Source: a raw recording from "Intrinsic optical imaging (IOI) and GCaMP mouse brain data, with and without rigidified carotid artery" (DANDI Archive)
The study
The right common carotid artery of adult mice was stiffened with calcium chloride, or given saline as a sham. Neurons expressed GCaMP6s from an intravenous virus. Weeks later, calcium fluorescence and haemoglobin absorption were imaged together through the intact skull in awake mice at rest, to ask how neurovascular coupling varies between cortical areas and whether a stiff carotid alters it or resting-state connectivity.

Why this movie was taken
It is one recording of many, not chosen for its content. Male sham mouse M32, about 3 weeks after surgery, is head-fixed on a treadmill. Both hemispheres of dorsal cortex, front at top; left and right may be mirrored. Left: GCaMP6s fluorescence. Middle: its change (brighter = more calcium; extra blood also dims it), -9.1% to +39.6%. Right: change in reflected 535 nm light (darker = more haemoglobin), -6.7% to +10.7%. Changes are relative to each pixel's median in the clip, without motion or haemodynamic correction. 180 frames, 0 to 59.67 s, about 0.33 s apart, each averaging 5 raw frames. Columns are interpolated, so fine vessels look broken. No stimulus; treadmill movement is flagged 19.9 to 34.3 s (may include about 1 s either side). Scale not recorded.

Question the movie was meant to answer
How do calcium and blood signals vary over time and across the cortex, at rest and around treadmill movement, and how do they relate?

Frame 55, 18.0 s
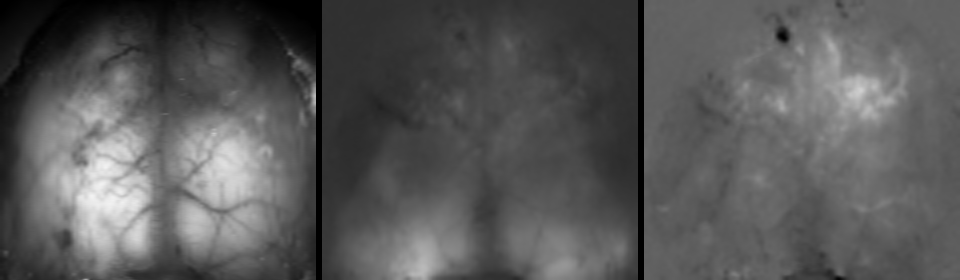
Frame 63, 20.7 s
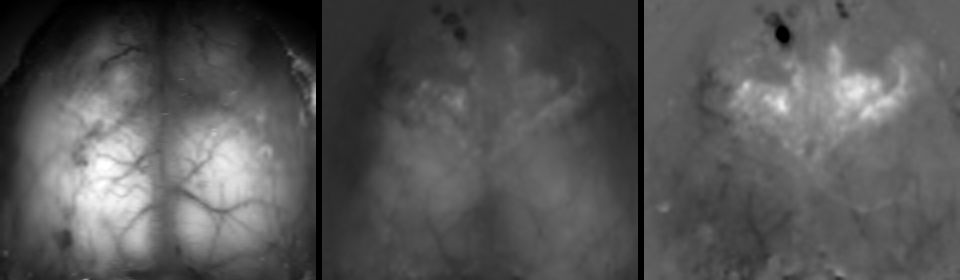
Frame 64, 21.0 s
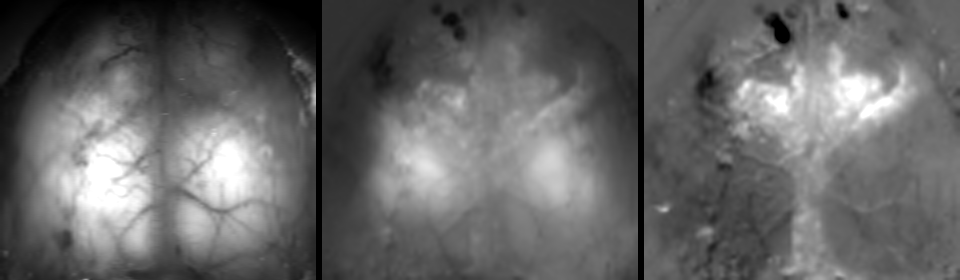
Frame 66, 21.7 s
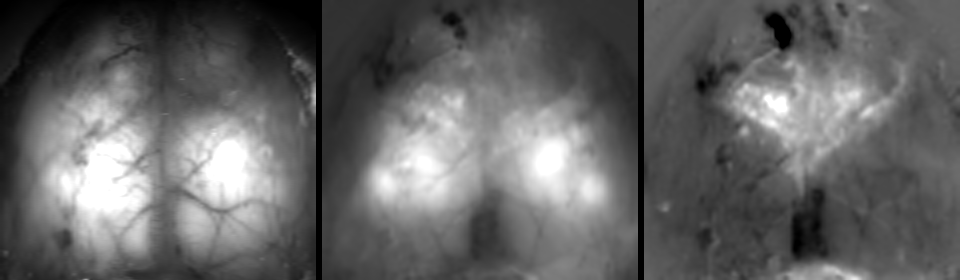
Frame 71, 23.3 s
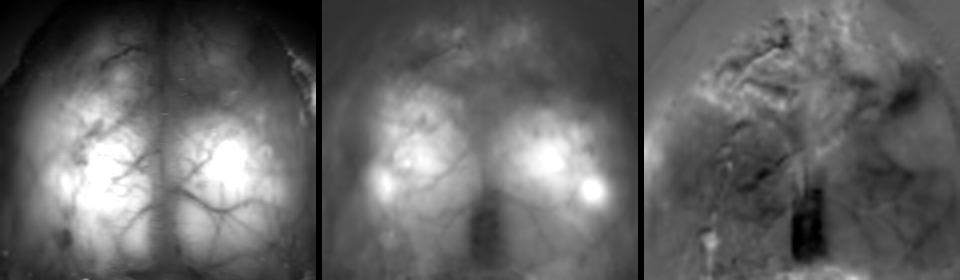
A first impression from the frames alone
Frontal reflectance changes stop at a V-shaped border, suggesting a bone or dural compartment rather than cortex. Seen: the granular frontal area is bright before and early in the bout (17.0 to 21.7 s) and dark from about 40 s to the end. In both states its rear edge is a similar V with its apex at the midline, and it does not follow the calcium patches. Known: the coronal sutures meet near bregma, and skull marrow and dura contain their own blood. Inference: much of this signal may come from frontal-bone marrow, dura or the optical boundary at the suture, so calling it frontal cortical blood volume could mislead neurovascular maps through intact skull. Veins running along the border are an alternative.

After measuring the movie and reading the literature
A V-edged frontal signal, only half fixed
In one mouse, the front of the imaged brain brightens and darkens as one block whose right rear edge stays put while its left edge shifts, and most of it lacks the delayed blood response to nerve activity seen behind it, but whether the signal comes from bone, the brain's covering or the cortex could not be tested.

What could not be tested comes first. These files contain no image of bregma or sutures, no depth information and no red channel, so neither the match to the suture nor the layer of origin is shown. The V was seen in 1 of 2 mice.

In this mouse, green reflectance over frontal cortex changes as a block with a V-like rear edge, bright before and at the start of the run, dark from about 40 s. The V is only half fixed. Taking its position from frame 66 and testing it at 16-20 s and 40-60 s, the right arm is the best of 21 positions in both, with steps of +1.06 and -1.17%. The left edge lies 20 px further forward. A symmetric V ranked poorly in six slow maps, and free fits failed at 27 s. Each pixel is referenced to its own median, so the bright and dark states partly mirror one another. Running frames are unreliable.

Rest is more telling. With slow drift removed, left and right frontal patches correlate 0.95 and 0.84, but right frontal and the area behind it only 0.11 and 0.17. In-plane motion is then below 0.1 px, with r 0.06 and -0.29 to the signal. Normally calcium rises and reflectance falls about a second later. That lobe appears in 37 and 39 of 60 tiles behind the V but only 5 and 2 of 27 in front. In front, both channels instead rise and fall together, in 27 and 21 of 27 tiles.

The other mouse narrows this. In its first rest period, 16 of 27 front tiles show the lobe and none the zero-lag rise, as hoped. In its second, 20 of 27 front and 24 of 60 posterior tiles show the zero-lag rise, without a V. The signature can therefore occur without such a compartment, perhaps after running. This mouse's own midline sinus does not show it strongly either.

The first reader's caution is reasonable: most of this block does not behave like ordinary coupled cortical blood volume during this minute. The bone or dural cause is unproved. I give a superficial vascular or fluid layer about 40% (frontal marrow alone 10%), an optical or mechanical cause 35%, true motor-cortex blood volume 20%, processing 5%. Frame-1 bands along the V suggest veins; marrow on both sides of sutures in published skulls and the shifting left edge speak against a bone compartment.

The paper's Methods and the passages searched do not mention it. Distinct meningeal and draining-vein responses during locomotion are published (PMC11931294). What remains new is one mouse's V-edged frontal block, a warning worth checking with a suture overlay and this mouse's other sessions.

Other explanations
1. Optical or mechanical cause (axial or sub-resolution displacement of brain or skull, tilt, glue or bubble): about 35%. For: slow values track the small shift (-0.84), a dark blob at (137,33), noisy run, left edge that moves, paper names bubbles and scratches. Against: fast coherence at rest with almost no in-plane shift; fluorescence changes too. Axial motion cannot be measured here.
2. Frontal (motor) cortical blood volume with an oblique motor-sensory border: about 20%. For: that border also converges on the midline (established anatomy); calcium seed map shows a V; the other mouse's rest 2 also shows zero-lag dominance. Against: lobe in only 5/27 and 2/27 front tiles against 37/60 and 39/60 behind.
3. A vein along the border: explains the thin lines and frame-1 bands, not the filled block; may co-exist.
4. Processing, averaging or excerpting: about 5% for the whole effect. Interpolated columns cannot make oblique arms; background is flat; dim-pixel damping acts mainly on dim edges. But the per-pixel median makes early and late states mirror one another, so the sign reversal is not two independent events; 2 px smoothing and 5-frame averaging blur edges and sub-second motion; clipping reaches 2.3% of panel pixels in some frames; one 60 s excerpt with a long run may not represent the 10 min recording.

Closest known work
NEAREST, PMC11931294 (opened): in awake mice locomotion gives an early haemoglobin fall in meningeal and large draining veins, distinct from whisker cortex. Same: non-cortical vessels contribute distinct signals. Differs: individual veins at locomotion; no frontal block, V edge or resting zero-lag coupling. What is left as new: only the description, in one mouse, of a coherent frontal block with a V-like edge.
PMC8553857 (opened): marrow vessels of mouse frontal and parietal bones lie near sutures. Candidate anatomy; no haemodynamics.
PMC13249855 (opened): separates calvarial from cortical vessels by depth. Differs: dye imaging.
PMC4181491 (abstract only): most dural vessels constrict during locomotion.
PMC13012183, PMC5559068, PMC8826313 (passages): skull windows; passages found report no frontal V.
PMC12119086 (abstract only): haemodynamic occlusion of fluorescence.

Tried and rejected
- Per-column edge detection failed on the grain; free two-arm fits failed at 27 s and on mean absolute change and were unstable on seed maps.
- Fixed symmetric V: poorly supported. Fixed frame-66 V: right arm supported, left arm not.
- My first conclusion that static fluorescence has no step at the V was too strong: there is a 14-15% step, well placed only on the left.
- Specificity of the zero-lag signature: failed in rest 2 of the other mouse.
- Pure in-plane motion: little support at rest; axial motion untestable.
- V in the other movie: not found.
- A search for frontal decoupling in running mice found no matching paper.

